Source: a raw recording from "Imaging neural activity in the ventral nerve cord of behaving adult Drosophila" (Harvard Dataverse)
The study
The authors open the dorsal thorax of tethered adult flies to image nerve cord neurons and neck-connective axons by two-photon microscopy while the fly moves its legs on a spherical treadmill.

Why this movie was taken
It is one whole trial of many, collected to learn what Moonwalker Ascending Neurons (MANs), previously studied by artificial activation, do during natural behaviour. There is no control group. Left: x-z cross-section of the neck connective in a MAN > GCaMP6s; tdTomato female; cyan is GCaMP6s (calcium), red is tdTomato (activity-independent), white is both. A dorsal and a ventral pair are labelled, but spots are not individually identified; the fly's left/right is unrecorded. 0.104 µm/px horizontally; vertical is depth, scale unknown. Each frame averages 2 scans, smoothed, at fixed contrast, without added motion correction; shifts or changes shared by both colours suggest tissue motion. Right: infrared side view, one snapshot per frame, so steps and walking direction are not resolved; yellow is a computed tint marking pixels that moved during that frame; black means no video (it covers 0.8-245.4 s). 300 frames, 0.821 s apart. Air puffs at 193.2 and 196.2 s; behaviour is otherwise spontaneous.

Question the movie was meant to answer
Does calcium in these axons change over the trial, and is any change related to the fly's movements?

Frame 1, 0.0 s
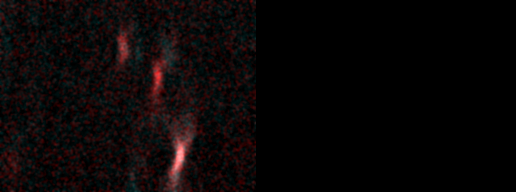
The movie shows axons of Moonwalker Ascending Neurons, cut in cross-section as they run through the neck connective. These neurons have cell bodies in the ventral nerve cord and send axons up to the brain, so they can tell it what the body's motor circuits are doing. In earlier work, artificially activating neurons of the moonwalker line contributed to backward walking, but that does not show when MANs fire naturally. When spikes invade an axon, calcium enters through voltage-gated channels and GCaMP6s brightens within a few hundred milliseconds, then fades over seconds. A rise in GCaMP6s without a matching rise in tdTomato would therefore suggest firing, while a change shared by both suggests that the axon shifted in the thin imaging plane.

At this moment calcium looks low in two of the three clear profiles, which are dominated by tdTomato with little GCaMP6s. The deepest profile shows both reporters, which could mean higher resting calcium or simply more indicator, and one frame cannot separate these. A fourth axon is expected from two pairs but is not clearly resolved; faint GCaMP6s beside the profiles could be dim processes or background. No behaviour video exists yet, so this is a provisional starting level with the fly's movement unknown.

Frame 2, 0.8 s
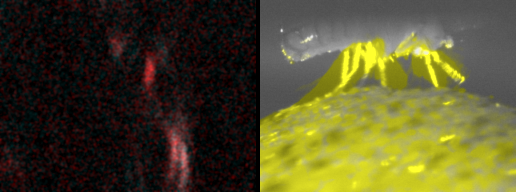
The fly is moving its legs vigorously and turning the ball, most likely walking, yet the MAN axons show no clear calcium rise. The motion tint covers several legs, the space they swept through and most of the ball's surface, so leg motor circuits in the nerve cord must be active. Direction is unresolved, and with no earlier video we cannot say when the bout began.

In the connective, all three profiles shift slightly together and the shallowest fades in tdTomato, which calcium should not affect. The tissue is therefore probably being displaced as the body moves, carrying axons partly out of the imaging plane. The deepest profile now looks dimmer and split into two strands. These could be one axon caught at two positions in the averaged scans, or two neighbouring axons. GCaMP6s does not rise clearly relative to tdTomato in any profile. One frame this close to the start cannot show whether walking drives MANs: the axons may not have fired yet, or the calcium may still be building.

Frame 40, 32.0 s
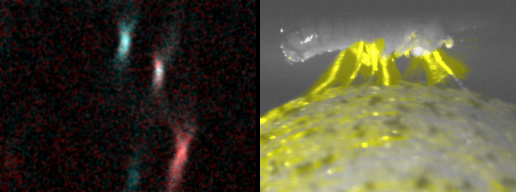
The two shallower MAN axons now show calcium rises that come and go, each building during a walking-like bout and decaying over several seconds afterwards. In the opening bout GCaMP6s climbs from 1.6 s and peaks near 4.9 s, just after the legs stop turning the ball. It then decays while the forelegs alone keep moving, so the signal at 5.7 s is largely carried over from the bout and is nearly gone by 11.5 s. The next bout, from 13.1 to 19.7 s, brings calcium up again by 16.4 s. The fly then stands nearly still, and from 20.5 to 27.1 s the signal fades with a time constant of about 4 s at similar axon positions, as expected if firing stops and calcium and indicator decay. A third bout starts at 27.9 s with calcium low, and calcium is climbing now.

The shallow pair reaches half of its rise about 1.6-3.3 s after the legs start. A signal that sums firing and decays this slowly would lag a bout by about that much, but axons that begin firing after the legs start would look similar.

The deepest axon carries more tdTomato and so looks less responsive, yet its GCaMP6s also more than doubles relative to tdTomato in the second and third bouts. A faint GCaMP6s-rich profile beside it, possibly the fourth axon, brightens as well.

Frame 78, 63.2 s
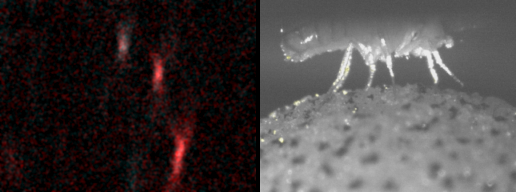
MAN calcium rises and falls twice here, each time building during leg movement and outlasting it. At 36.9 s, with the fly moving vigorously, GCaMP6s is high in the shallow pair and the probable fourth axon, and the deepest axon has risen about fivefold relative to tdTomato from its level before the bout. By 42.7 s the fly stands still and calcium has fallen.

The next bout starts at 46.8 s. At 47.6 s calcium is still low in the shallow pair and only beginning to rise in the deepest axon, and within another 2.5 s the shallow pair is bright. The doubled profiles show the connective being displaced, but the rise in GCaMP6s relative to tdTomato is not explained by that. Calcium stays high through a short pause near 51 s and until the legs stop at about 56 s.

The three main axons then fade together by 63.2 s without changing position, supporting calcium and indicator decay. The fourth profile does something different: it surges just as the fly stops and is at its brightest around 57.5 s, while the others are already falling. It may fire when movement ends, although it has no visible tdTomato to rule out a shift into the plane. At 47.6 s all three main profiles double with similar spacing, so the split at 0.8 s was probably one axon caught at two positions.

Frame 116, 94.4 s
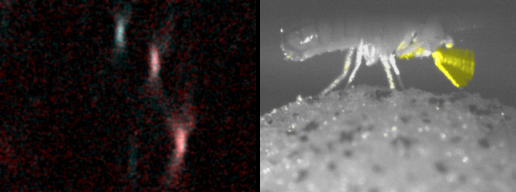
MAN calcium rises strongly twice more and weakly a third time, each time during whole-body leg movement. At 68.1 s, near the end of a 4 s bout, GCaMP6s is high in the shallow pair and has risen in the deepest axon too; the shallowest axon had roughly doubled within a single 0.8 s interval, so the indicator itself can respond fast. By 73.9 s the fly holds its forelegs off the ball with only small movements, and calcium is low.

The next bout starts at 77.1 s. Calcium in the shallow pair stays low for about 3 s of vigorous leg movement, including 78.8 s, then jumps and is at its brightest by 83.7 s. Slow indicator build-up alone should start at once, so this delay suggests that MAN firing began, or strengthened, after the legs did. All profiles double at 83.7 s, as a displaced connective would produce, but GCaMP6s also rises relative to tdTomato, which displacement alone should not cause.

Leg movement resumes in fits from 87.0 s, yet the shallow pair dims until about 91 s. All three main axons then rise again, the deepest most strongly in proportion, before the walking stops near 93 s. Now the fly sweeps its forelegs before its head, probably grooming, over a nearly still ball, and the intermediate calcium is a signal already falling from that last rise.

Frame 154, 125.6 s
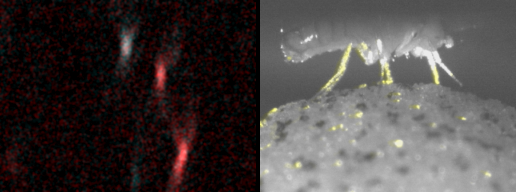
MAN calcium falls to a low point, then rises strongly twice. From 93.6 to 98.5 s all three axons decline steadily while the fly keeps sweeping its forelegs, and at 99.3 s GCaMP6s is low in every axon although the probable grooming goes on. Foreleg movement of this kind therefore does not sustain MAN calcium.

The low calcium at 105.1 s is only the first moment of a new bout. Within about 1.6 s all three axons have brightened, while the fly is still moving vigorously, so this rise is quick and begins during the movement. At 110.0 s, about a second after the legs slow to a stop, all three main axons remain bright and the deepest reaches its highest level so far, perhaps from extra firing as walking ended.

Calcium has only partly decayed when movement resumes at 114 s. Walking displaces and distorts the profiles at 114.9 s, but the shallow pair stays at an intermediate level for about 3 s and then climbs to a peak near 119-120 s. At 120.6 s, as the legs come to rest, the shallow pair is about as bright as at 110.0 s and the fourth profile is bright, while the deepest axon is clearly lower. The labelled axons may therefore be recruited differently. Now the fly is nearly still and calcium has mostly decayed.

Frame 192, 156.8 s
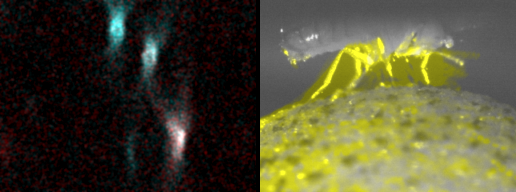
MAN calcium rises strongly in two long movement periods, with smaller changes between and within them. The first begins at 126.4 s, and for about 4 s of vigorous walking the shallow pair stays low. The deepest axon has already doubled its GCaMP6s relative to tdTomato by 130.5 s, when the shallow pair has not yet risen. The shallow pair then climbs from 131.3 s and is very bright by 136.2 s, with the deepest axon higher still. A lag of 4 s is too long for the indicator, given how fast this signal can rise, so shallow-pair firing probably starts later within the bout.

A short bout near 140 s brings a small rise. At 141.2 s it doubles the shallow profiles, and one copy of each axon is richer in GCaMP6s; calcium may have changed between the two averaged scans, or they caught different planes. With the fly nearly still at 146.1 s, calcium has partly decayed.

The last period starts at 146.9 s and has two peaks. All three main axons rise to a maximum near 150 s, the deepest as strongly as the shallow pair in proportion, dip as movement slackens near 151-153 s, and rise again from 154 s to stay high now. At 151.8 s calcium is therefore falling from the first peak, not starting to rise.

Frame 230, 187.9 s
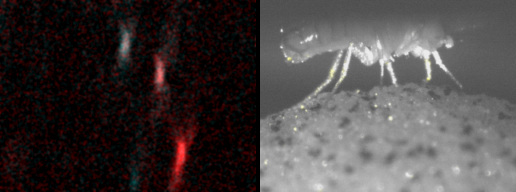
MAN calcium falls through a pause, rises in two more walking bouts and then decays again. The fly is nearly still from 160 to 167.4 s, and GCaMP6s fades in all three main axons in parallel with a time constant of about 2-3 s, as expected if firing stopped and the indicator decayed. The shallowest only looks slower because it starts brighter. Walking resumes at 168.3 s; the deepest axon rises first, by 169.9 s, and the shallow pair follows about a second later. By 172.4 s calcium is high in the shallow pair, and the faint fourth profile doubles along with the other axons, supporting a real process in the same displaced connective.

From 174.0 to 179.7 s only the forelegs move noticeably and the ball barely turns. GCaMP6s falls through all of this, so the signal at 177.3 s is mainly residual, with perhaps weak foreleg-related drive in the shallowest axon, which levels off above its resting value.

A 3 s bout at 181.4-183.8 s brightens the shallow pair again, but the deepest axon barely changes, so walking is not sufficient for its rise and the two groups can act independently. As the fly stops, the fourth profile brightens sharply and peaks near 185.5 s, while the shallow pair is already fading and the deepest stays low. Now the fly is still and calcium is decaying, though some GCaMP6s remains in the shallowest axon.

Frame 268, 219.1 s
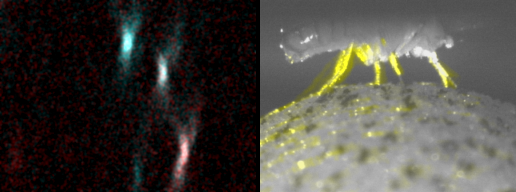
The air puffs are followed by vigorous walking and a calcium rise that reaches the MAN axons at different times. At 192.9 s, around the first puff, the nearly still fly has little GCaMP6s in any axon. Movement begins within about half a second of that puff, and the deepest axon starts to brighten in the same frame; it climbs about eightfold relative to tdTomato by 197.0 s. The shallow pair stays low for about 4 s of movement and then jumps at 197.8-199.4 s, after the second puff. The puffs could act through walking or through sensory input, and spontaneous bouts gave similar rises, so a puff-specific response is not shown.

The two groups then separate. From 200 s the shallow pair dims while the fly still turns the ball vigorously, and it stays low through most of the following 11 s, apart from a small rise at 208.5 s. The deepest axon and the fourth profile keep much of their GCaMP6s during this walking. Brief pauses near 204 and 207 s let the deepest axon decay, but the shallow pair was dimming before them. Vigorous walking therefore goes with calcium in the deepest axon but not in the shallow pair here.

At 212.6 s the shallow pair jumps to high calcium in under a second, while the fly is still walking and just before it stops, so it remains bright at 214.2 s with mainly a foreleg moving. Another short bout takes it to a second peak near 218 s, and it is still bright now as movement ends. MANs of the shallow pair may follow particular actions or late parts of a bout rather than walking vigour.

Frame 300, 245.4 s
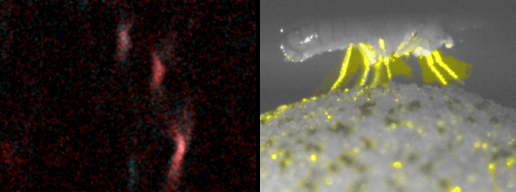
The MAN axons fall silent or nearly so, go through one more strong calcium rise and return to rest, and then begin to separate again in a last bout. By 223.2 s the fly is still and GCaMP6s has dropped in all three main axons, so most of the signal can clear within about 4 s. At 228.2 s, about a second into a new bout, the shallow pair is still low while the deepest axon has already begun to brighten. By 229.8 s the shallow pair is bright too, and by 232.3 s all three main axons are high.

Calcium in the shallowest axon peaks near 233.9 s, just as the ball stops turning, then decays while only the forelegs move. At 236.4 s the remaining signal is what that decay would leave, so foreleg-related firing is not needed to explain it. Calcium is low again at rest by 241.3 s.

In the final bout, from 242.9 s, the deepest axon rises severalfold relative to tdTomato within a second and the fourth profile reappears faintly, while the shallow pair is still low now, 2.5 s into the movement. The movie ends too soon to tell whether it would follow. The fourth profile stays faint at 232.3 s, so it does not always follow the shallow pair.

Across the trial, MAN calcium clearly changes and often accompanies movement, but does not simply report it; walking direction remains unresolved.

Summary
Moonwalker Ascending Neurons send axons from the ventral nerve cord toward the brain and can relay information about body movement. When they fire, calcium enters the axon and GCaMP6s brightens against the tdTomato reference. In this trial GCaMP6s rose repeatedly, about six- to sevenfold relative to tdTomato in each of the three clear axons, including the deepest, which only looks less responsive because it carries more tdTomato. The fly made about 17 bouts of whole-body leg movement, and nearly every one was accompanied by a rise in the shallow pair, often near 1.6-3.3 s after the legs started and sometimes after 4 s or more (126.4, 193.7 s). At rest the signal decayed with a time constant of roughly 2.5-5 s, so calcium still seen in a nearly still fly (58.3, 110.0 s) is largely carried over. The two shallow axons rose and fell together, while the deepest often differed: it rose first in some bouts (130.5, 193.7, 228.2, 243.8 s), stayed bright when the shallow pair dimmed during walking (201-211 s), and barely responded to one bout (183.0 s). A faint fourth profile sometimes surged as the fly stopped (57.5, 185.5 s). The air puffs were followed by walking and a rise resembling those in spontaneous bouts. Movement sometimes displaced or doubled all profiles. The trial ended in a bout with the shallow pair low and the deepest axon rising.

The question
Calcium clearly changes over the trial, and tissue motion cannot expland it: tdTomato in the second and deepest axons is on average the same in movement and at rest, whereas GCaMP6s is about 1.5 times higher in movement, and GCaMP6s fades from 58.3 to 63.2 s with axon positions and tdTomato unchanged. The changes are related to movement. Leg and ball movement, smeared by a slow decay, correlates with GCaMP6s/tdTomato in all three axons (about 0.7, against at most 0.31 when the two records are shifted out of register). The link is still loose: the shallow pair is high in only about 60% of moving frames and stays low for several seconds of vigorous walking at 126-131, 194-197 and 201-211 s. In another fly of the same line, walking bouts lasting more than 10 s passed with low calcium. Other work reports that MANs encode pushing on the ball and backward walking more prominently than forward walking [PMC10076225]; such actions could be what drives the rises here, but walking direction and pushing are not resolved. Cause and effect, and any puff-specific response, also remain open.

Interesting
1. The shallow pair often begins to rise seconds after the legs do, yet can roughly double within 0.8 s (66.5-67.3, 211.7-212.6 s). Indicator slowness therefore does not explain the longest lags, and MANs probably fire at particular actions within or near the end of a bout. Classifying pushing, backward and forward walking from ball rotation and leg tracking, then aligning calcium to each, would test this; electrophysiology would settle the timing.

2. The deepest axon and the shallow pair carry partly different signals. Each can be high during movement while the other is low, the clearest case being 201-211 s. If they are the ventral and dorsal MANs, the two types may receive different inputs. The difference is measured as a ratio to tdTomato, so I am fairly confident of it in this fly, but not of the identities. The fourth profile's surges at stops lack a tdTomato reference. Lines labelling each pair separately, in several flies, would test it.

3. Movements confined to the forelegs, probably including grooming, do not sustain MAN calcium: it falls throughout the episodes that follow bouts at 5-9, 94-99, 174-180 and 234-238 s. MANs may respond to whole-body actions more than to foreleg movement. A weak contribution could be hidden under the decay; dusting flies to evoke long grooming bouts, and comparing these with walking, would test it.

